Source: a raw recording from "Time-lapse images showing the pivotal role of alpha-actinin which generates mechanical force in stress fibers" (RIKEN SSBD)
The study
The authors reduce the actin crosslinker alpha-actinin in mouse C2C12 myoblasts with an shRNA against all four isoforms (a knockdown, not a knockout) and compare them with cells expressing a non-targeting shRNA. The archive holds confocal movies of stress fibers, FRAP of GFP-actin, and 4-hour migration movies on fibronectin-coated glass or soft gel.

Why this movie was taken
It is one of several recordings in a single-cell migration assay, collected to compare knockdown and control cells on different substrates. These are knockdown cells, seeded sparsely on a 2.3 kPa fibronectin-coated polyacrylamide gel and grown overnight. Grey is phase contrast only (37 C, 5% CO2), with no fluorescence, so neither alpha-actinin nor actin is visible. 25 frames, 10 min apart, 0 to 240 min; 0.441 µm per pixel, field 353 x 265 µm. No stimulus or drug is recorded. One of 7 focal planes (2 µm apart) is shown throughout, at fixed contrast, without drift or background correction. Bright halos may clip; whole-field brightness changes are probably instrumental, and stationary blurred rings or shading probably out-of-focus material or optics (both inferred).

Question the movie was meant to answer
How do the shape and position of alpha-actinin knockdown cells on a soft gel behave over 4 hours?

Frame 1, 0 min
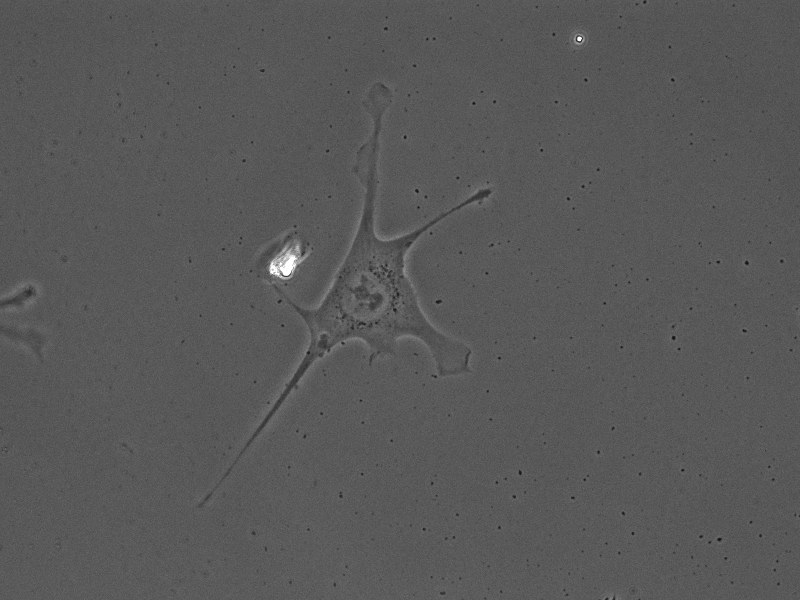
A C2C12 myoblast crawls by coupling three activities: actin polymerisation pushes out protrusions, integrins grip the fibronectin, and myosin II pulls on actin bundles to draw the body forward and free the rear. Alpha-actinin normally crosslinks those bundles and helps tie them to adhesions. This cell has reduced, not absent, alpha-actinin, and its 2.3 kPa gel yields under traction, so the recording asks whether it can still hold its shape, choose a front and move.

At the start the cell is well spread and multipolar, with no single obvious leading edge. Its thin body sends out several arms: one about 70 µm long that ends in a small flattened fan, a tapered process of nearly 90 µm pointing the opposite way, a thinner one with a dense tip, and a broad lamella whose dark rim is probably a ruffle or fold. The smooth inward-curving margins between arms suggest that the cortex is under tension between anchored tips, so some contractility probably remains. The flat interphase nucleus shows dark nucleoli, and granules, probably lysosomes, mitochondria or lipid droplets, crowd around it. A short process reaches toward a highly refractile body, possibly a dead cell or debris. One still frame cannot tell which arms are growing or retracting, or show what the knockdown causes.

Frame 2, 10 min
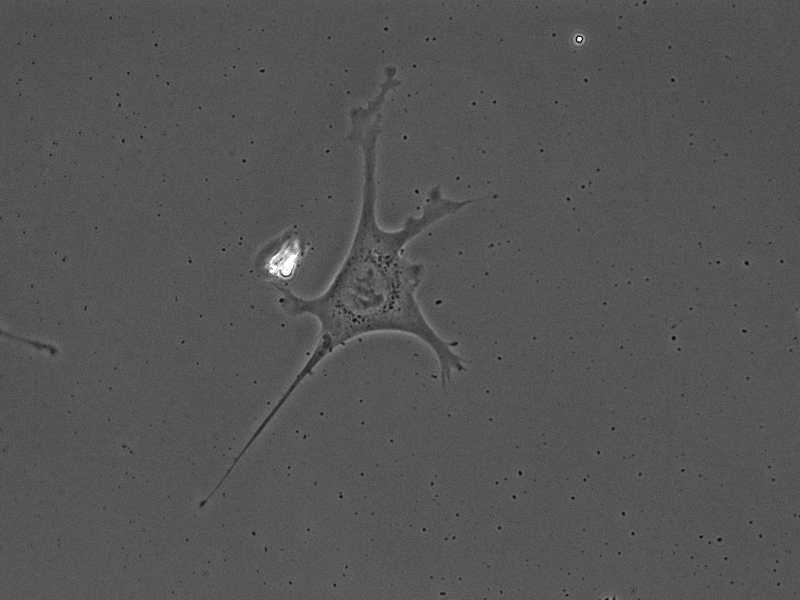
The cell remodels nearly every arm at once but still commits to no single front. Probably local Rac/Arp2/3-driven actin assembly in some arms competes with contraction or adhesion loss in others. The formerly thin arm with the dense tip has widened into a ruffled lamella, and a fine thread still runs to near its old tip. The longest-fanned arm has pushed its tip about 9 µm farther, though the fan has narrowed; the thin lamella that already flanked its shaft has become ragged and now lies some 15-20 µm nearer the tip. Small lobes have also grown beside the nucleus and toward the refractile body.

Opposite these, the broad lamella has withdrawn into pointed strands, probably retraction fibres held by remaining adhesions. The small neighbouring protrusion has gone, leaving one smooth, inward-curving margin, consistent with continuing tension. The nucleus has shifted only about 3 µm toward the extending arm, while the tip of the long tapered process stays anchored. Adhesion and contraction therefore still work to some degree, but without a control cell this restlessness cannot be credited to the knockdown.

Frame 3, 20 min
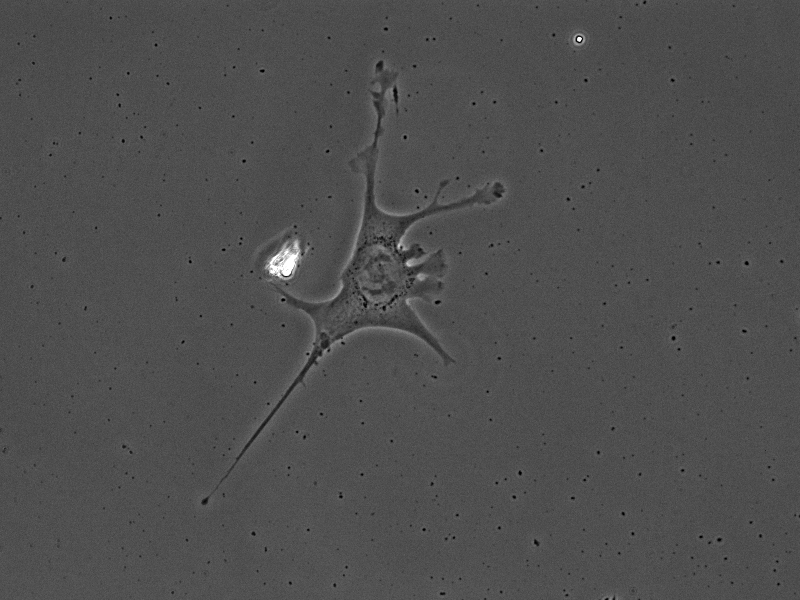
The cell now concentrates new protrusion on the flank beside its nucleus and on the neighbouring arm, a first hint of bias but not yet a settled front. The small lobe there has become three separate flaps, the farthest reaching about 9 µm beyond it. They probably form by branched-actin assembly at several sites, with the clefts held back by contraction or weaker adhesion. The adjacent arm has filled out along its old thread and slightly past its tip, ending in a dense ruffled club, while most lamella along its shaft has collapsed to one side branch.

Elsewhere, the strands opposite have retracted to a single point, and the lobe toward the refractile body has thinned to a taper. The longest-fanned arm has narrowed behind a ragged tip; the dark sliver beside it could be shed membrane or debris.

The nucleus has moved about 8 µm, away from the tapered process, whose tip barely shifts. That fits the cell body being pulled toward newer adhesions while the likely rear stays anchored.

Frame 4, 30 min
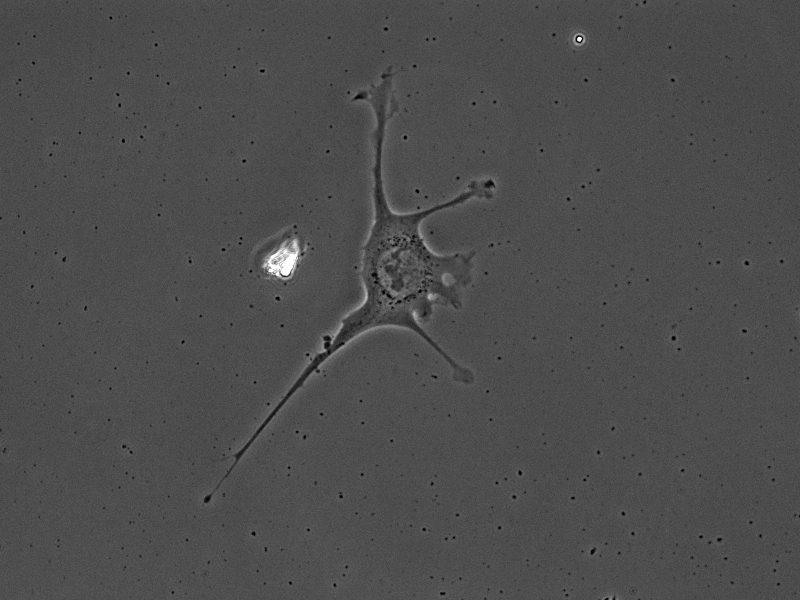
The cell strengthens its bias toward the flank beside the nucleus: the protrusions there advance while the opposite side lets go. The three flaps have largely joined into a lamella reaching about 12 µm farther. It surrounds a bright round gap, probably a cleft closed off as actin-driven edges met beyond it, though a raised fold is possible. A small rounded lobe has appeared beside it. The neighbouring arm that had shrunk to a point has regrown by about 10-12 µm and ends in a new fan, so its earlier retraction was reversible.

The process toward the refractile body has withdrawn by about 35 µm into a smooth margin, probably through adhesion release followed by contraction. As this side narrows, it uncovers a small dark clump beside the base of the tapered process that has stayed in place while the cell moved, so it is probably debris on the gel. The nucleus moves about 10 µm toward the new lamella, while the tapered process keeps its tip anchored and its base is drawn out, as expected of a rear under tension.

The ruffled arm shortens slightly and loses its branch. The longest arm re-forms a forked fan, and the sliver beside it is gone; a resorbed fold or debris that drifted off would look alike.

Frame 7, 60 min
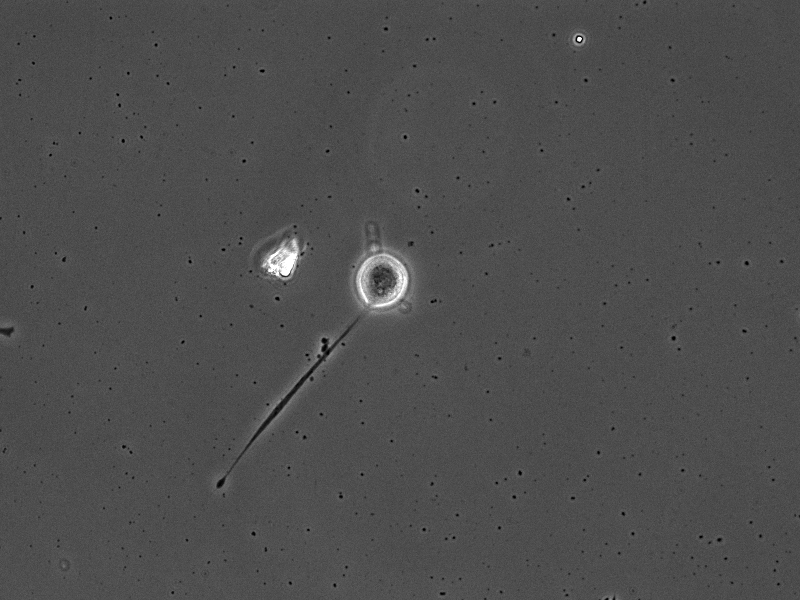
The cell stops exploring and rounds up, probably entering mitosis, so the bias toward the flank beside the nucleus never became a lasting front. It first went on probing, putting out a new ragged lobe on the opposite side by 40 min. By 50 min the flank lamella and that lobe had been withdrawn, the arms had thinned to cords, and the nuclear outline and nucleoli had become less distinct.

In the last 10 min the body contracts into a bright sphere about 23 µm across. In other cells, such rounding combines adhesion disassembly, RhoA-driven cortical myosin tension and osmotic pressure. This cell can therefore still round up strongly with reduced alpha-actinin.

Only the long tapered process remains as a roughly 100 µm tether. Its tip slides about 9 µm toward the body, so its anchorage is yielding. A tubular projection and a small round one are probably an arm remnant and a bleb. Chromosomes are not resolved, so detachment or early death remains possible; division or respreading would decide.

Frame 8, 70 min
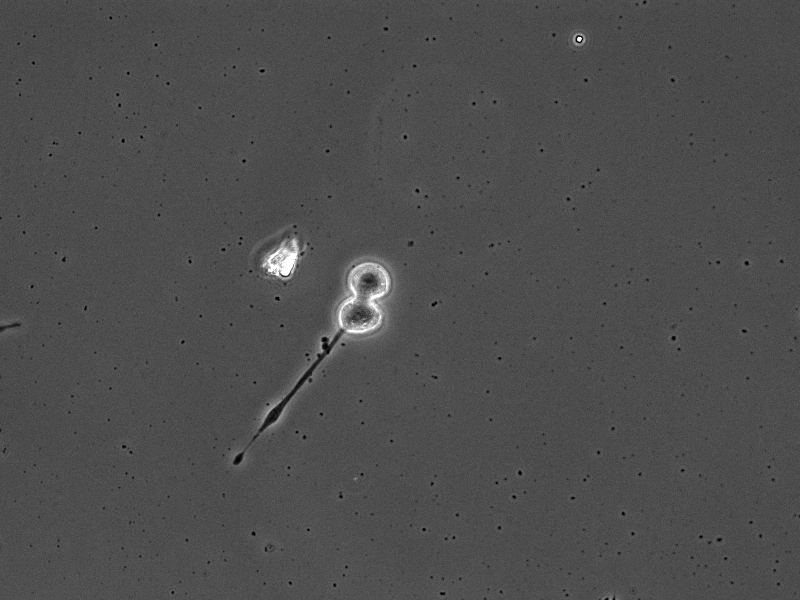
The cell is dividing, which confirms mitosis and rules out the detachment or early death left open at 60 min. Within 10 min the single sphere has become two similar-sized lobes about 18 µm across, joined by a neck of roughly 7-8 µm. Anaphase has therefore probably occurred, and a RhoA-activated ring of actin and myosin II is pinching the equator. The dark centre of each lobe probably includes separated chromosomes, though phase contrast cannot prove it. Reduced alpha-actinin does not prevent furrowing here. In other mammalian cells, depleting alpha-actinin speeds ingression, but 10 min sampling without a control cannot test that.

The lobe nearer the tether retains it, as the tether shortens from about 100 to 73 µm: its tip slides roughly 13 µm inward while the body shifts toward it. The shaft bulges near its far end, probably where cytoplasm gathers during retraction. The tubular and small round projections are gone, probably resorbed.

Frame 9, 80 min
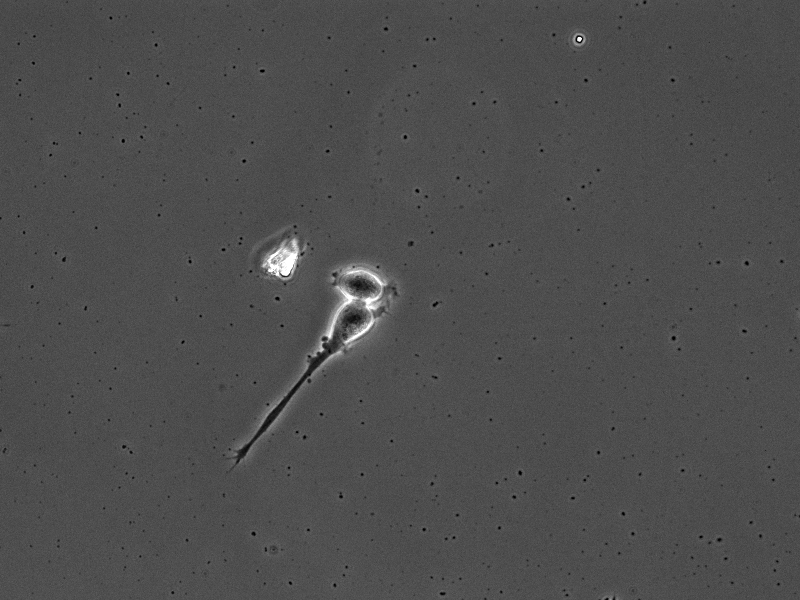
The two daughters are leaving mitosis and starting to respread, while still pressed together at the waist. Their bright halos weaken, and short ragged lobes appear on both flanks of the far daughter and beside the junction. In other cells, falling Cdk1 activity lets cortical tension relax and integrin adhesions re-form while Rac-driven actin assembly resumes; that probably applies here. The waist remains about 6-7 µm wide, so furrowing may have slowed, but halos blur its edges and abscission cannot be judged.

The tether changes from retracting to gripping. Its beaded end has become a splayed, spiky fan reaching about 4 µm farther out, probably through new filopodia and adhesions, and the shaft bulge has evened out. The nearer daughter becomes pear-shaped and flows into the thickened shaft, probably reusing it as a ready-made arm, while both daughters shift about 4 µm toward it. Reduced alpha-actinin therefore still permits early respreading, and the daughters begin with unequal shapes.

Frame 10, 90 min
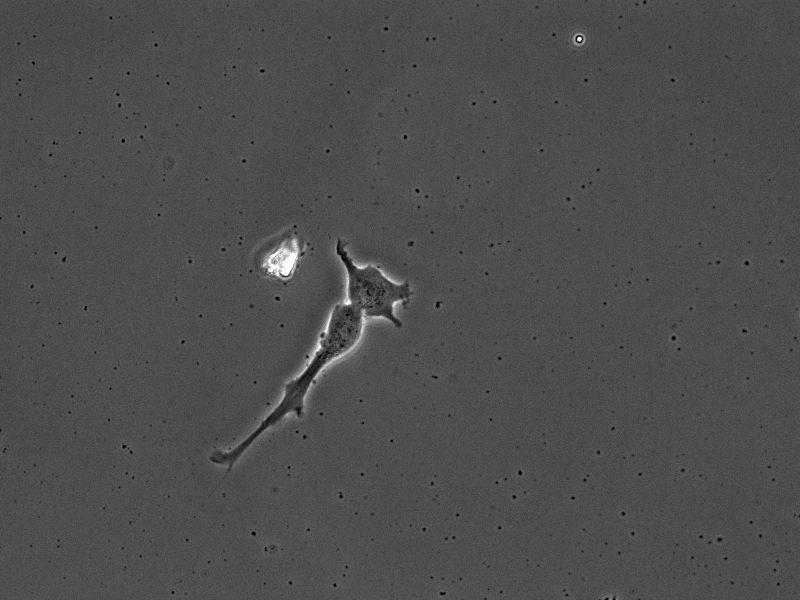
Both daughters leave the rounded state and flatten onto the gel within 10 min. Their bright halos thin to narrow rims, and the dark centres give way to granular cytoplasm. Cortical tension is probably relaxing while integrin adhesions re-form and actin-driven protrusion spreads the cells. Nuclei are re-forming, presumably, but their outlines are not clear.

The far daughter becomes multipolar: one small flank lobe grows into an arm roughly 16 µm long, and its other protrusions advance by about 6-8 µm. Smooth inward-curving margins between them suggest that contractility has returned along with adhesion. The nearer daughter elongates into the old tether, which now widens into a spiky lamella midway and rebuilds its tip as a broad foot about 7 µm beyond the former spikes. This supports reuse of the inherited arm.

The two bodies move apart, their centres separating from about 15 to 21 µm, probably through opposing traction. A join roughly 6-7 µm wide remains, so cell contact and an unfinished cytoplasmic bridge cannot be told apart.

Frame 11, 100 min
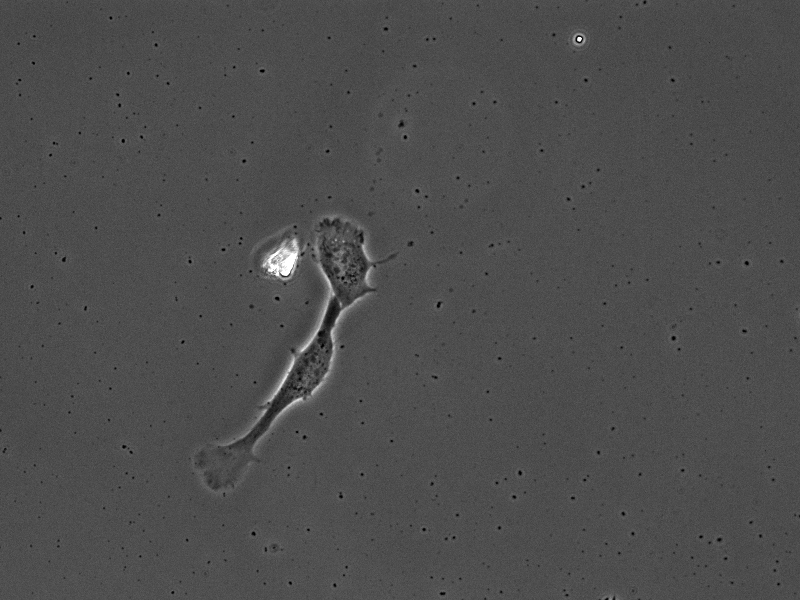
The daughters polarise in opposite directions and pull apart. Their body centres separate from about 21 to 50 µm in 10 min, while their junction shifts only about 8 µm. Each probably concentrates Rac/Arp2/3-driven assembly at the end away from its sister, while myosin draws the cytoplasm forward.

The far daughter gives up its multipolar shape: its arm beside the refractile body broadens into a ruffled front about 10 µm past the old tip. Its two other arms now trail as a thread and a short spike, their tips displaced about 18 µm, so those adhesions probably released. The nearer daughter flows about 24 µm down the inherited arm, absorbing its midway lamella, and the foot opens into a thin fan roughly 25 µm wide. The tether, once a trailing anchor, now leads.

Behind it, a stalk about 5 µm wide meets the sister at a sharp oblique border. That favours contact between separate cells, but a thin midbody bridge could remain unseen. Low alpha-actinin still permits rapid polarisation here.

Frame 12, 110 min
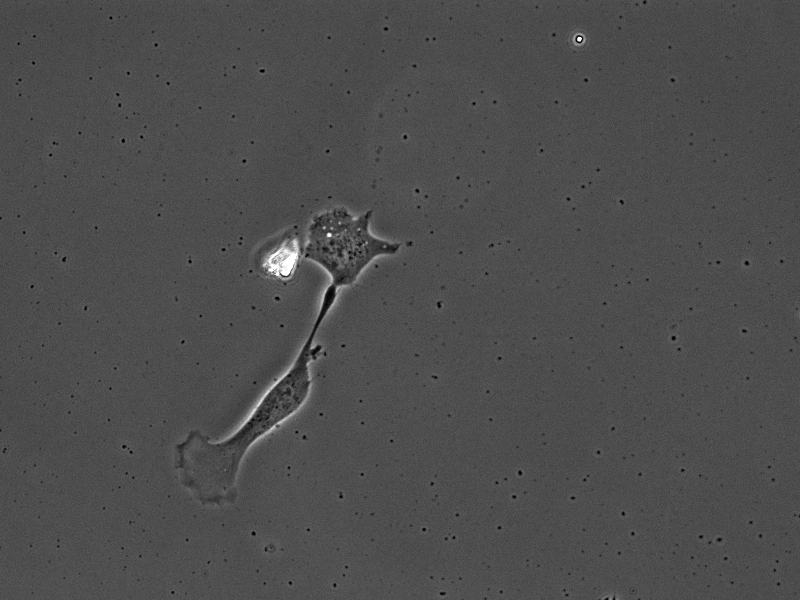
The daughters keep pulling apart, but only the nearer one holds a single front. Its centre moves about 19 µm toward the fan, which widens to about 32 µm and advances roughly 8 µm behind a dark ruffled rim, consistent with sustained Rac/Arp2/3-driven assembly on new adhesions. Its body has slid past the small dark clump that has lain beside the tether's base since before division and was shifted only a few micrometres in passing; that is debris on the gel, not membrane the daughter leaves behind.

The centres are now about 74 µm apart, and the stalk has been drawn out to about 2 µm at its thinnest. It ends in a small swelling against the sister, so the daughters remain joined or adherent; abscission is still unproven.

The far daughter turns multipolar again, so its polarity at 100 min was brief. The trailing thread has become a broad arm with nearly the same tip position, probably refilled along surviving adhesions, while a new arm forms beside it and another lobe reaches the refractile body. Bright round vesicles up to about 2 µm near its former front are probably macropinosomes from ruffling, though swollen vacuoles are possible.

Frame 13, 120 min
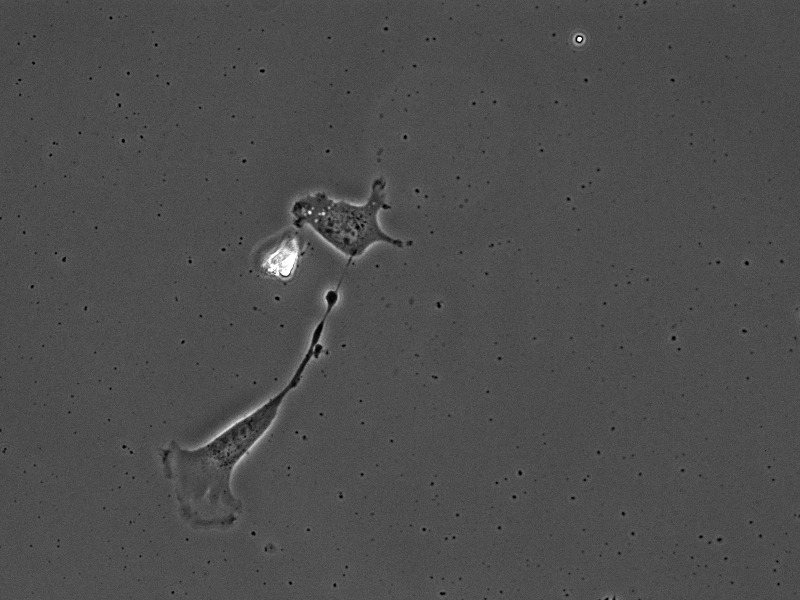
The daughters have almost severed their connection by crawling apart, their centres now roughly 105 µm apart, up from about 74 µm. The far daughter's margin draws back about 14 µm while the swelling at the end of the stalk stays put, now a bulb about 5 µm wide. Only a thread under 1 µm thick joins them. It could be a stretched midbody bridge or a membrane tether, so abscission remains unproven. The bulb seems too large to be just a midbody; it is probably pooled cytoplasm at an anchored tail.

The nearer daughter's body flows about 25 µm into its fan, which spreads and advances another 6-9 µm. Its trailing half thins to a beaded tail, as expected when the body advances faster than rear adhesions release.

The far daughter shifts only about 10 µm. It ruffles above the refractile body, where bright vesicles still cluster, supporting macropinosomes. One arm extends about 14 µm while its neighbour thins over a fixed tip, so it remains multipolar.

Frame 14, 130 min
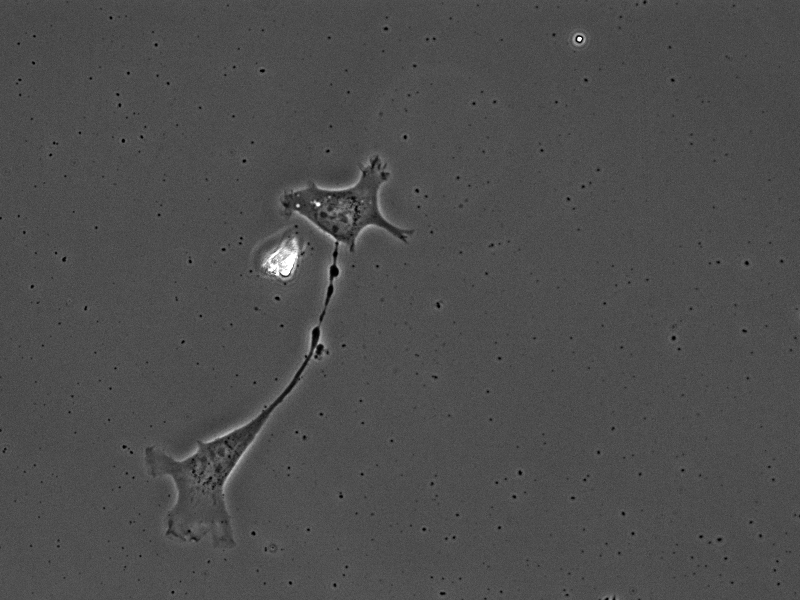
The daughters remain joined: their centres separate from about 105 to 120 µm, but the link reorganises instead of breaking. The thread under 1 µm thick has become a string of beads. The large bulb now lies about 11 µm closer to the far daughter, with a smaller swelling near its old place. That bulb was therefore not firmly anchored, as I had suggested. Cytoplasm probably redistributed along a thin, tense process whose weak cortex allows pearling. The link meets the far daughter about 7 µm along its margin from before, beside a new spike, so it may have slid or re-formed. Abscission remains unproven.

The nearer daughter's body advances about 12 µm, yet its fan splits into two lobes, reaching 7-10 µm farther on either side of an inward-curving margin. Protrusion probably persists at both corners while tension holds the middle.

The far daughter stays multipolar: its upper arm extends about 10 µm into a spiky tip and its side arm refills over a nearly fixed tip. Fewer bright vesicles remain, consistent with macropinosomes fusing or shrinking.

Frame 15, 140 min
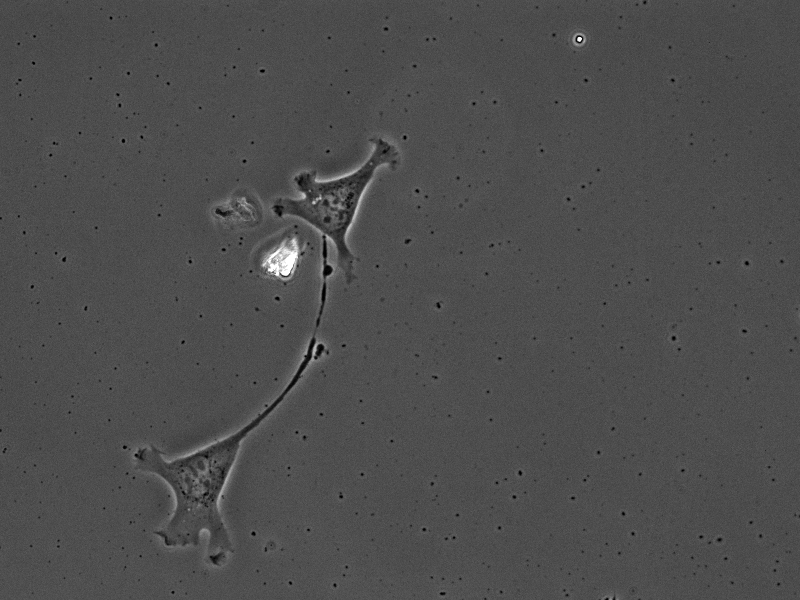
The daughters are still joined but separating more slowly: their centres move apart by roughly 11 µm, to about 130 µm, as each divides its protrusion among competing arms. The nearer daughter's body still advances about 9 µm. Its broad front splits again, with a rounded cleft between two lower prongs and the upper lobe shrinking to a claw, so sustained single-front polarity is fading.

The far daughter swaps arms. Its side arm, though spiky and anchored at 130 min, is gone, leaving a smooth margin, probably after adhesion release and contraction. The small spike near the link has grown about 13 µm into a lamella, and the upper arm ends in a fan.

In the link, the large bulb stays nearly level but now sits to one side of the thread, while the lower swelling has flattened into the shaft, probably as cytoplasm drains back. The link's end moves about 6 µm along the far daughter's margin. Its persistent curve suggests gel attachments along the shaft, since a free tense thread would straighten. Abscission remains unresolved. The body appearing beside the far daughter is probably drifting debris.

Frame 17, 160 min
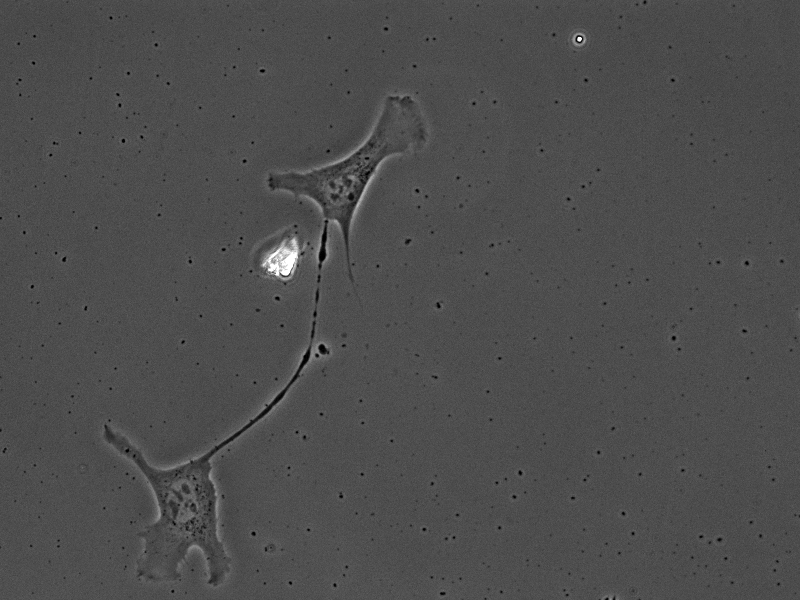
The daughters keep crawling apart: each body moves 10-13 µm over 20 min and their centres separate from about 130 to 155 µm, with neither settling on a single front. The far daughter now leans toward its upper arm, whose fan advances about 20 µm and widens to roughly 24 µm. Its two side lobes fused into one ruffled lamella by 150 min, then narrowed to a single arm. Its lamella beside the link collapsed into a thin tail, probably stretched as the body left. Its bright vesicles have disappeared, consistent with macropinosomes shrinking.

The nearer daughter advances both lower prongs by 10-16 µm, while the cleft persists but moves forward. Its claw, which I described as shrinking, has instead grown about 18 µm into a narrow arm.

The link holds. Its bulb becomes a spindle, and the thread beads more finely, consistent with pearling under tension. The straightened upper segment bends near a swelling that hardly moves, supporting gel attachment there. Abscission remains unproven.

